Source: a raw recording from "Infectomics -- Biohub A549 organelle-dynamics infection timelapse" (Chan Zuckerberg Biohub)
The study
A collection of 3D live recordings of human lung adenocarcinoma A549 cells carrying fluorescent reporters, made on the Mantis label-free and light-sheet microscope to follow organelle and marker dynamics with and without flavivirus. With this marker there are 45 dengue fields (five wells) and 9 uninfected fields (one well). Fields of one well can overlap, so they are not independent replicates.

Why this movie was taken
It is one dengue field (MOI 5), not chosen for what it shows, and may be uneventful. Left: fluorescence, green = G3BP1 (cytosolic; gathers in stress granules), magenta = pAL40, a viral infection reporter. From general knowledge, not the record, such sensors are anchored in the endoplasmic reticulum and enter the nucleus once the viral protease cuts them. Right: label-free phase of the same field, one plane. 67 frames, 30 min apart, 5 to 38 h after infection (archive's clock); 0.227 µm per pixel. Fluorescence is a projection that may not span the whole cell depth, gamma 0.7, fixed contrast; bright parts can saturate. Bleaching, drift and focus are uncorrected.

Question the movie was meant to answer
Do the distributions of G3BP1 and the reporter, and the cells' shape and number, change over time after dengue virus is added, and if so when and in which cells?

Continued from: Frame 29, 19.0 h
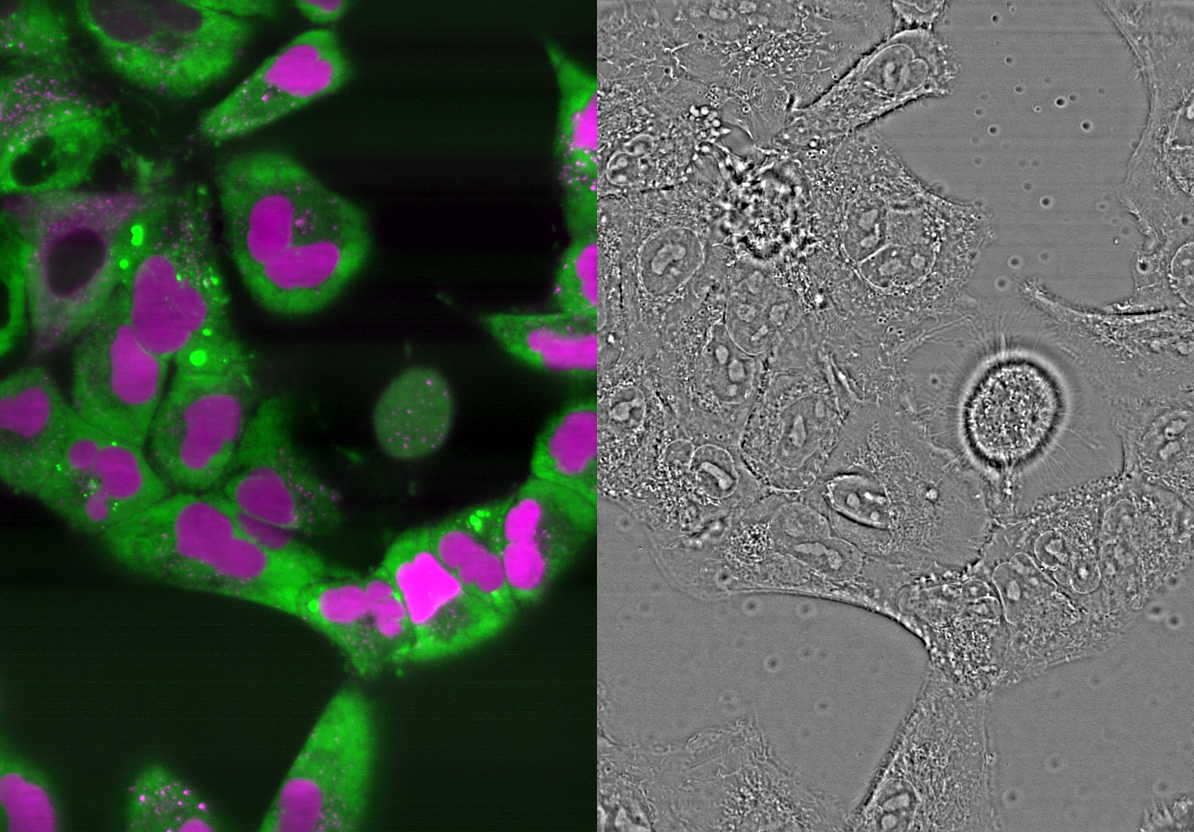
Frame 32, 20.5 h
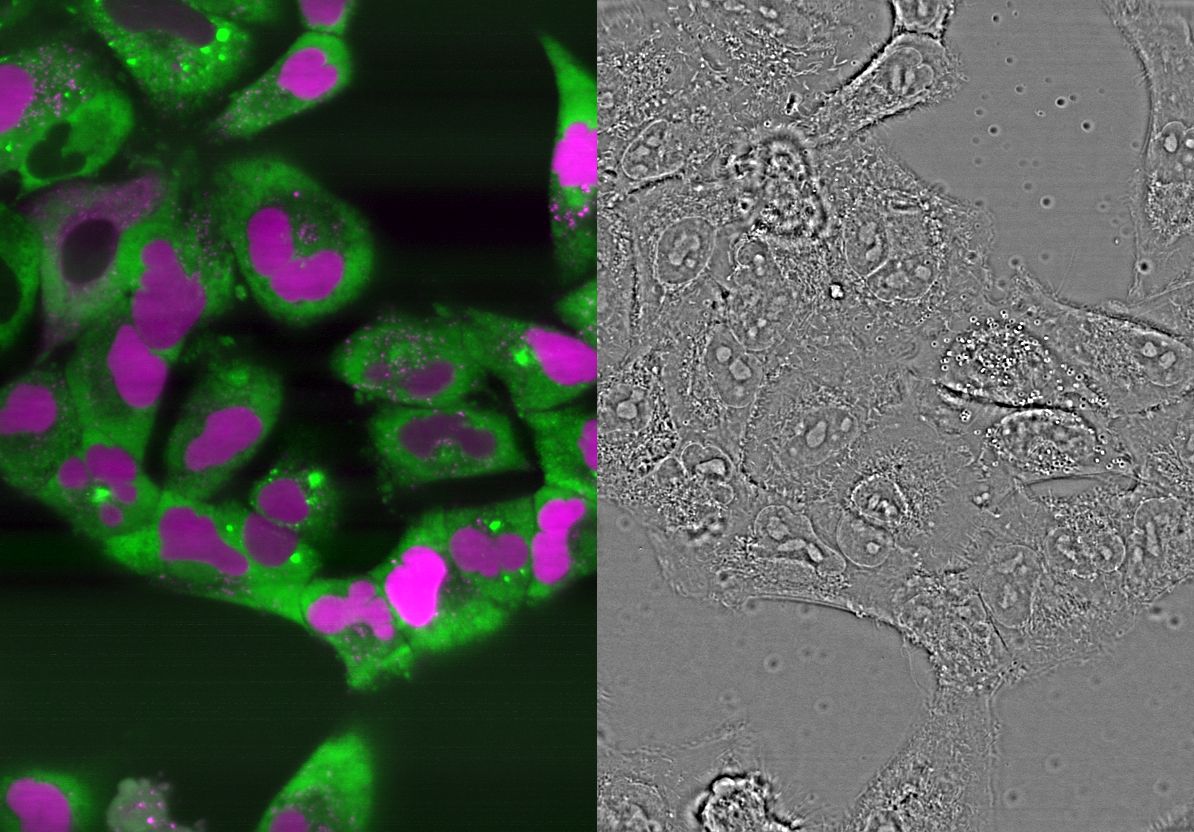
The central trinucleate cell has completed a division, confirming mitosis. At 19.5 h it breaks from a sphere into a rounded body joined to one blebbing mass, with a second mass apart. By 20.0 h two daughters re-form nuclei and by 20.5 h they lie flat, each with a lobed or multiple nucleus. The extra mass could mean a multipolar attempt with incomplete cytokinesis, but the poles are not resolved. Reporter returns to their nuclei at about the modest level seen just before division, fitting a small cleaved pool that is released and re-imported.

G3BP1 condensation is still turning over cell by cell. The upper-cluster cell loses its last large granules by 20.5 h, so they too are reversible, while foci return in the lower-cluster lobed cell. They also return at 20.0 h, and then enlarge, in the dim-nucleus cell at the upper edge: this is the first cell that condensed G3BP1, and it had been diffuse from about 18 to 19.5 h. Others coalesce beside the adjoining nuclei in the lower cluster. Granule formation is thus asynchronous, repeats within one cell, and is seen with both dim and bright nuclei.

A reporter-positive cell at the lower edge rounds at 20.0 h and is blebbing by 20.5 h; this could be mitosis or early death.

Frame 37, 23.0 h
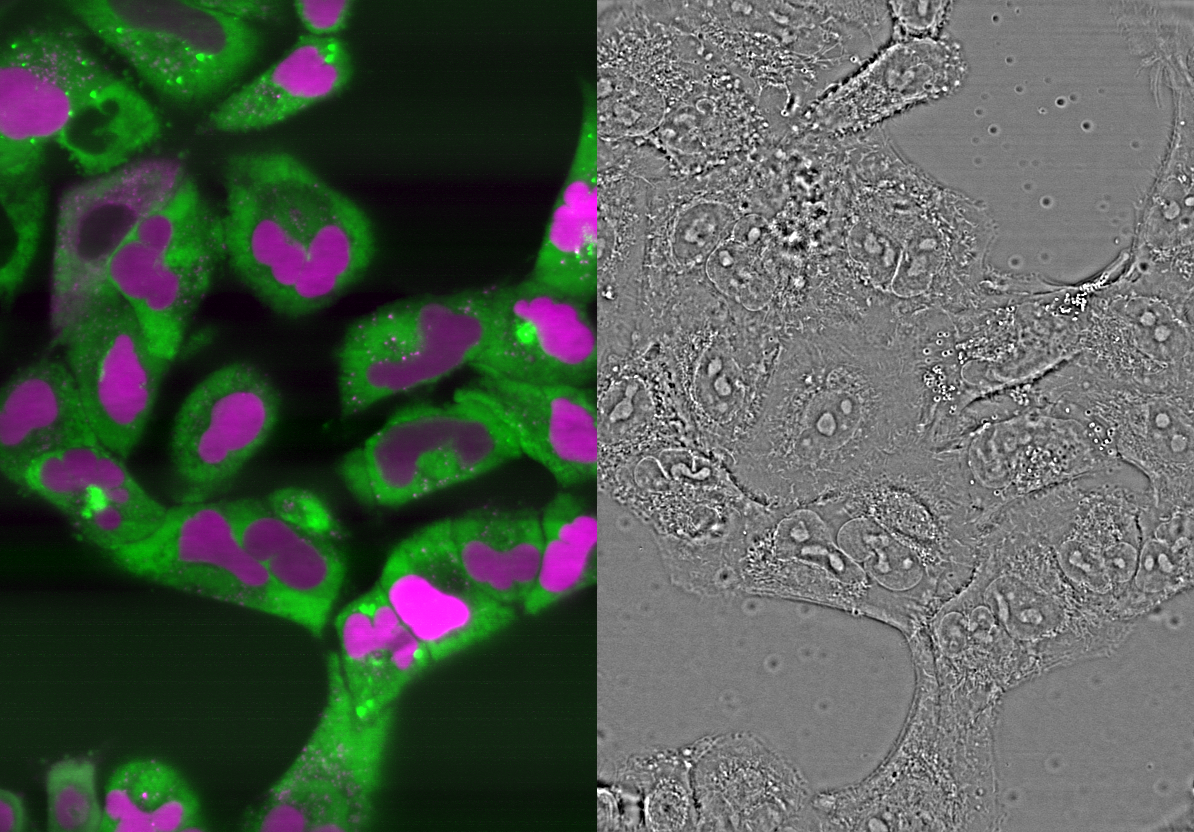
Reporter-positive cells still divide and survive here. The blebbing cell at the lower edge was in mitosis: by 21.0 h it has respread around a bright, lobed nucleus. Its neighbour then loses its nuclear boundary and rounds at 22.0 h, and by 23.0 h two compact bodies lie there, at least one with a faint nucleus, probably daughters.

G3BP1 condensation keeps cycling. The dim-nucleus cell at the upper edge has many foci at 21.5 h but only small ones by 23.0 h, while foci appear at the cluster's lower tip. In the lower cluster's lobed cell and a daughter of the original pair, G3BP1 stays concentrated beside indented nuclei. The trinucleate cell's daughters gain transient small foci, yet their nuclear reporter stays modest.

Of the two adjoining lower-cluster nuclei, the smaller shrinks and disappears by 21.5 h, leaving a G3BP1 clump. Rupture, fusion or overlap cannot be separated. The dead cell's remains flatten and scatter, perhaps through clearance by neighbours.

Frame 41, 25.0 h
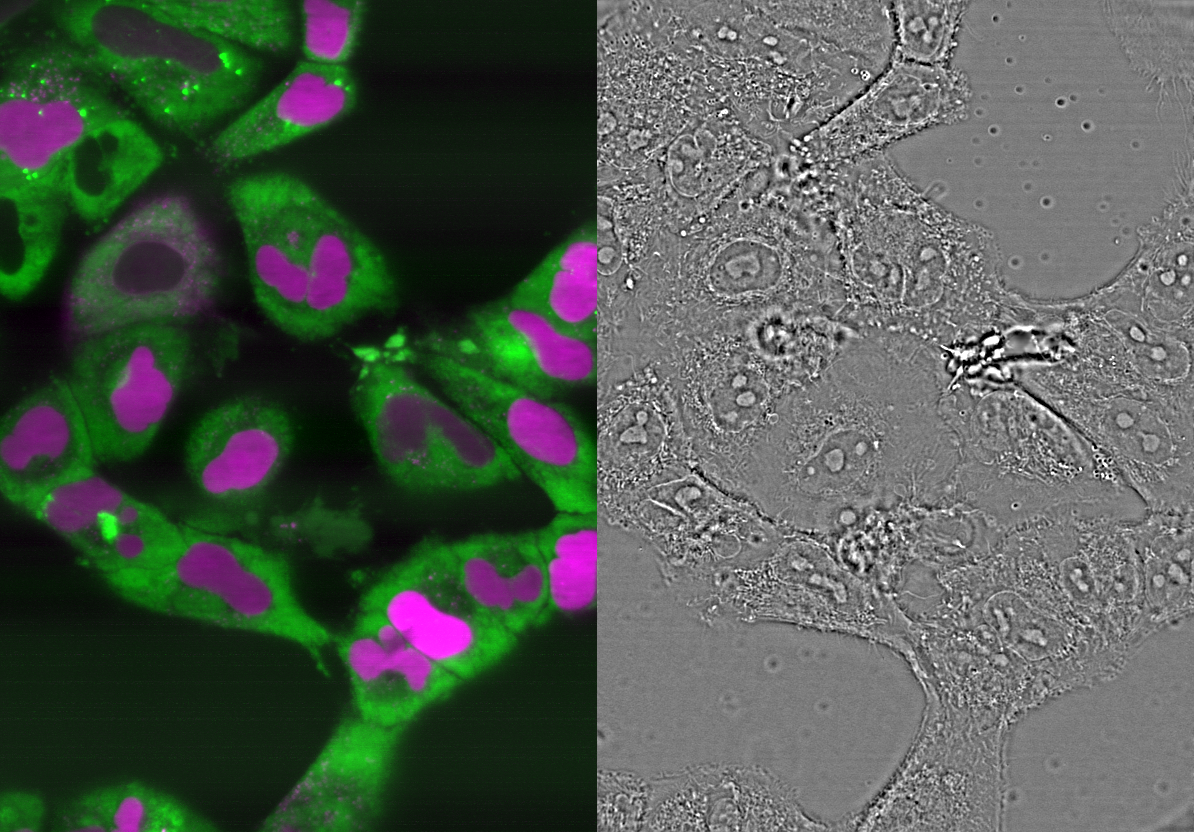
Cell death, rather than division, now dominates: three reporter-positive cells die within 2 h. One daughter of the trinucleate cell collapses by 23.5 h into blebs around a small, round nucleus, and by 24.5 h it has fragmented, with a compact reporter-positive body nearby. Its sister stays spread, so their shared history did not fix one fate. The right-hand cell of the adjoining lower-cluster pair and a lobed-nucleus cell in the upper cluster bleb at 24.0 h. By 24.5 h both are ragged and have lost their nuclear reporter, and most of their G3BP1 is gone by 25.0 h. Apoptosis followed by membrane rupture fits this sequence.

The dying nuclei had only modest to intermediate reporter, while the brightest cells survive. Reporter level therefore does not predict death, and without a control, virus cannot be assigned as the cause.

G3BP1 was largely diffuse just before the later two collapses; the lower-cluster clump had already dispersed by 23.5 h. Foci also fade at the cluster's lower tip but enlarge in the dim-nucleus upper-edge cell.

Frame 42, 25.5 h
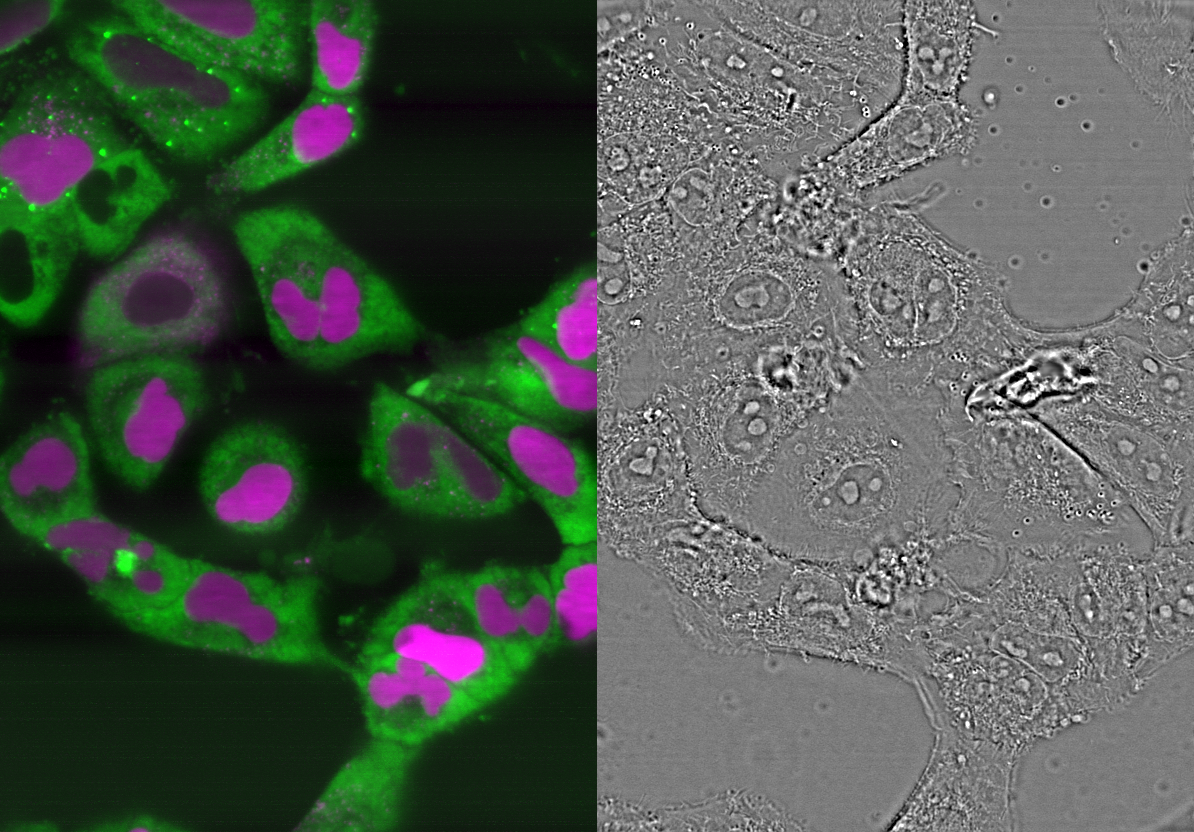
No further cell visibly dies in this half hour, so the burst of death has paused, while the remains of dead cells keep losing protein. The recorded field shifts by about 14 µm between 24.5 and 25.5 h, so cells missing from its lower edge have left view rather than died. Of the several G3BP1-rich fragments left beside the trinucleate cell's surviving daughter, mainly one stays bright, although the refractile debris persists in phase. The lower-cluster ghost also fades to a faint, rounder patch. Leakage through ruptured membranes or clearance by neighbours could explain both. The surviving daughter remains spread, with its nuclear reporter still modest.

G3BP1 condensation continues to turn over. In the dim-nucleus upper-edge cell, the large foci break up or dissolve into smaller, more scattered ones, while the clump beside the small nuclear bodies of the lower-cluster cell persists.

In one left-hand cluster cell, hazy reporter fills the cytoplasm around a darker nucleus, as expected for uncleaved, ER-anchored sensor. Two neighbours show little reporter in either compartment, so their dark nuclei may reflect low sensor expression rather than absence of infection.

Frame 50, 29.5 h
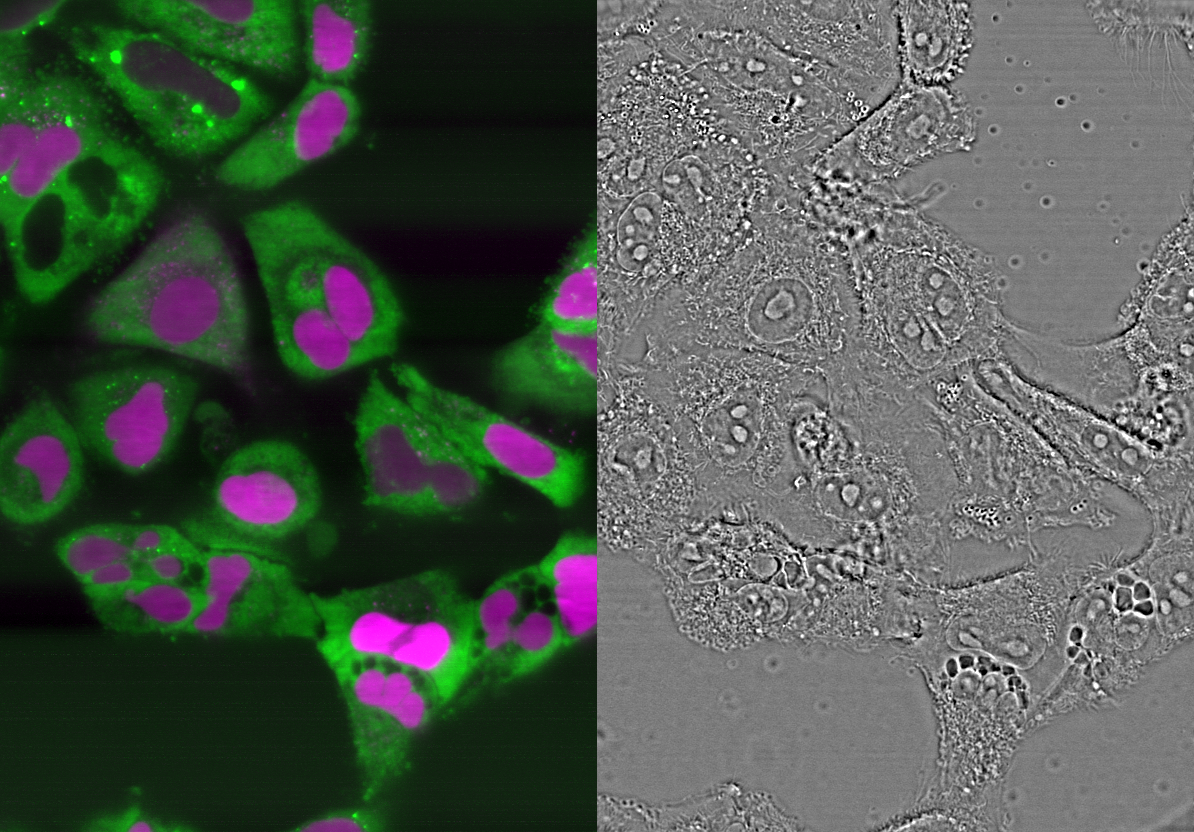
Some reporter-positive cells now develop large cytoplasmic vacuoles, a new stress-like change. In the right lower-cluster cell with a lobed nucleus, G3BP1-excluding holes emerge around 27.0 h and persist as clear compartments in phase. By 29.5 h its neighbour below the brightest nucleus has a chain of them, whereas one upper elongated daughter has large ones at 28.5-29.0 h that are gone by 29.5 h. Swollen endosomes, macropinosomes or ER could each do this. Other flavivirus studies report vacuolation, but nothing here shows the virus caused it, and these cells stay attached.

In the left-hand cell with hazy cytoplasmic reporter, the nucleus has been brightening since about 26 h; it matches the cytoplasm around 27.0 h and is clearly brighter by 29.5 h, while the cytoplasmic haze weakens. This opposite movement supports delayed cleavage better than expression alone.

Division also continues: a lower-cluster cell mixes reporter with cytosol at 27.5 h, blebs at 28.0 h, and has reporter-filled daughter nuclei by 29.0 h. Beside it, the persistent G3BP1 clump disperses, while the upper-edge cell again holds fewer, larger foci.

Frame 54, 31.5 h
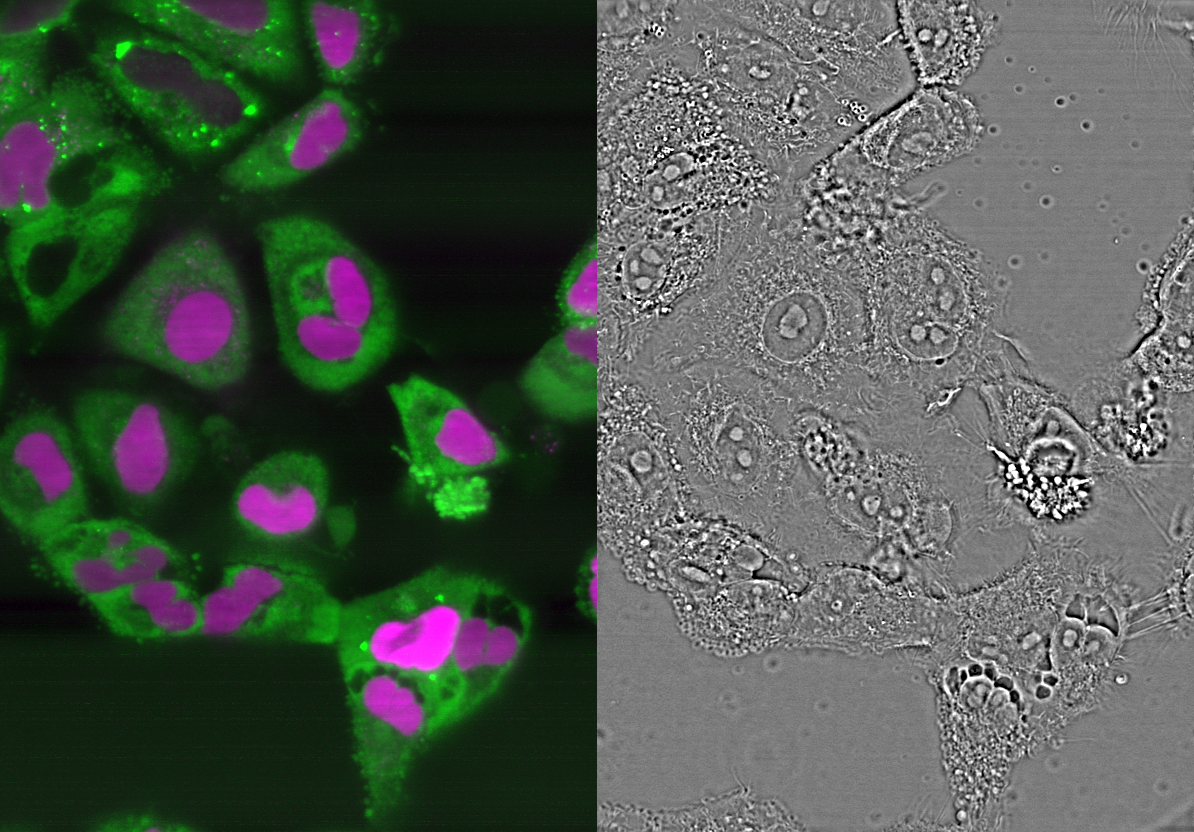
Death resumes in a dim-nucleus cell, probably the trinucleate cell's surviving daughter. It is still spread with a lobed nucleus at 30.5 h, but by 31.0 h it has become a blebbing sphere around a small reporter-positive core. The core has lost most of its visible signal by 31.5 h, while G3BP1 remains in the blebs and no daughter nuclei form. Apoptosis fits better than mitosis, with the plasma membrane probably not yet fully leaky. No obvious G3BP1 granules or large vacuoles preceded the collapse. Its reporter-bright elongated neighbour shortens but keeps its nucleus, perhaps because an attachment was lost.

The brightest-nucleus cell shows new G3BP1 foci at 30.0 h, and fewer, larger ones remain by 31.5 h, so strong reporter accumulation does not prevent condensation. The vacuolated cell below it blebs around 30.5 h yet respreads, and the right-hand one develops larger vacuoles; neither has died. Reporter keeps rising in the nucleus of the hazy-cytoplasm cell, supporting continued delayed cleavage.

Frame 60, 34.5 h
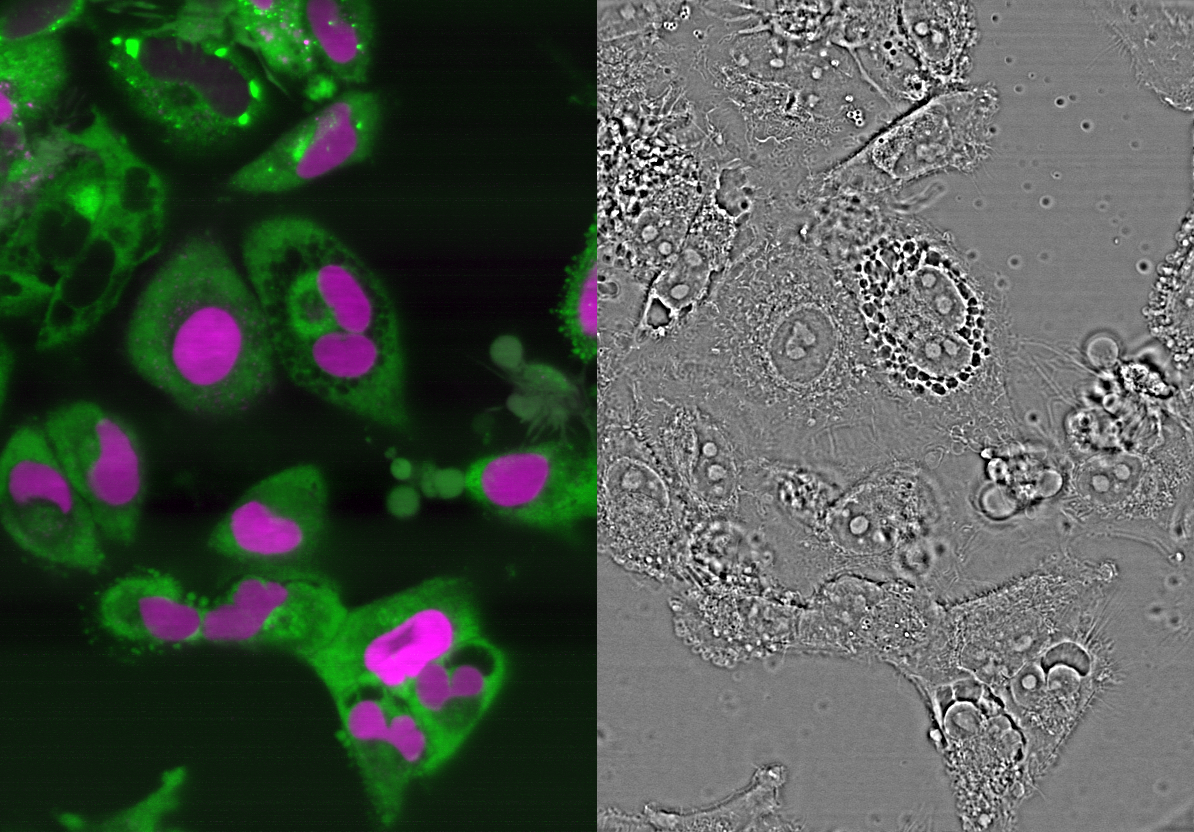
Vacuolation is spreading while cells continue to die. The binucleate cell surrounds its two reporter-filled nuclei with many phase-clear, G3BP1-excluding compartments that enlarge from about 32.5 h, yet it stays spread. Dim-reporter cells at the left also gain large compartments. In the two lower vacuolated cells, nuclei become more deeply lobed beside the vacuoles, perhaps through compression. Swollen endosomes or ER remain possible sources.

In the lower-left cluster, a cell with several reporter-positive nuclear bodies collapses at 32.0 h and loses its signals by 32.5 h, so its membrane probably ruptured. Another at the right edge swells into pale blebs. At the top edge, a modest-reporter cell that had gained G3BP1 foci is spread at 33.0 h but by 33.5 h is a pale, blebbing remnant on trailing fibres, with no nucleus seen. The left cell with a bright lobed nucleus loses that signal by 34.0 h and remains a ragged, refractile ghost at 34.5 h without daughter nuclei, so death is likely. The elongated neighbour respreads away from the earlier corpse, supporting temporary attachment loss.

The brightest-nucleus cell largely dissolves its G3BP1 foci by 33.5 h, while the upper-edge cell keeps large ones. Reporter still rises in the hazy-cytoplasm cell's nucleus.

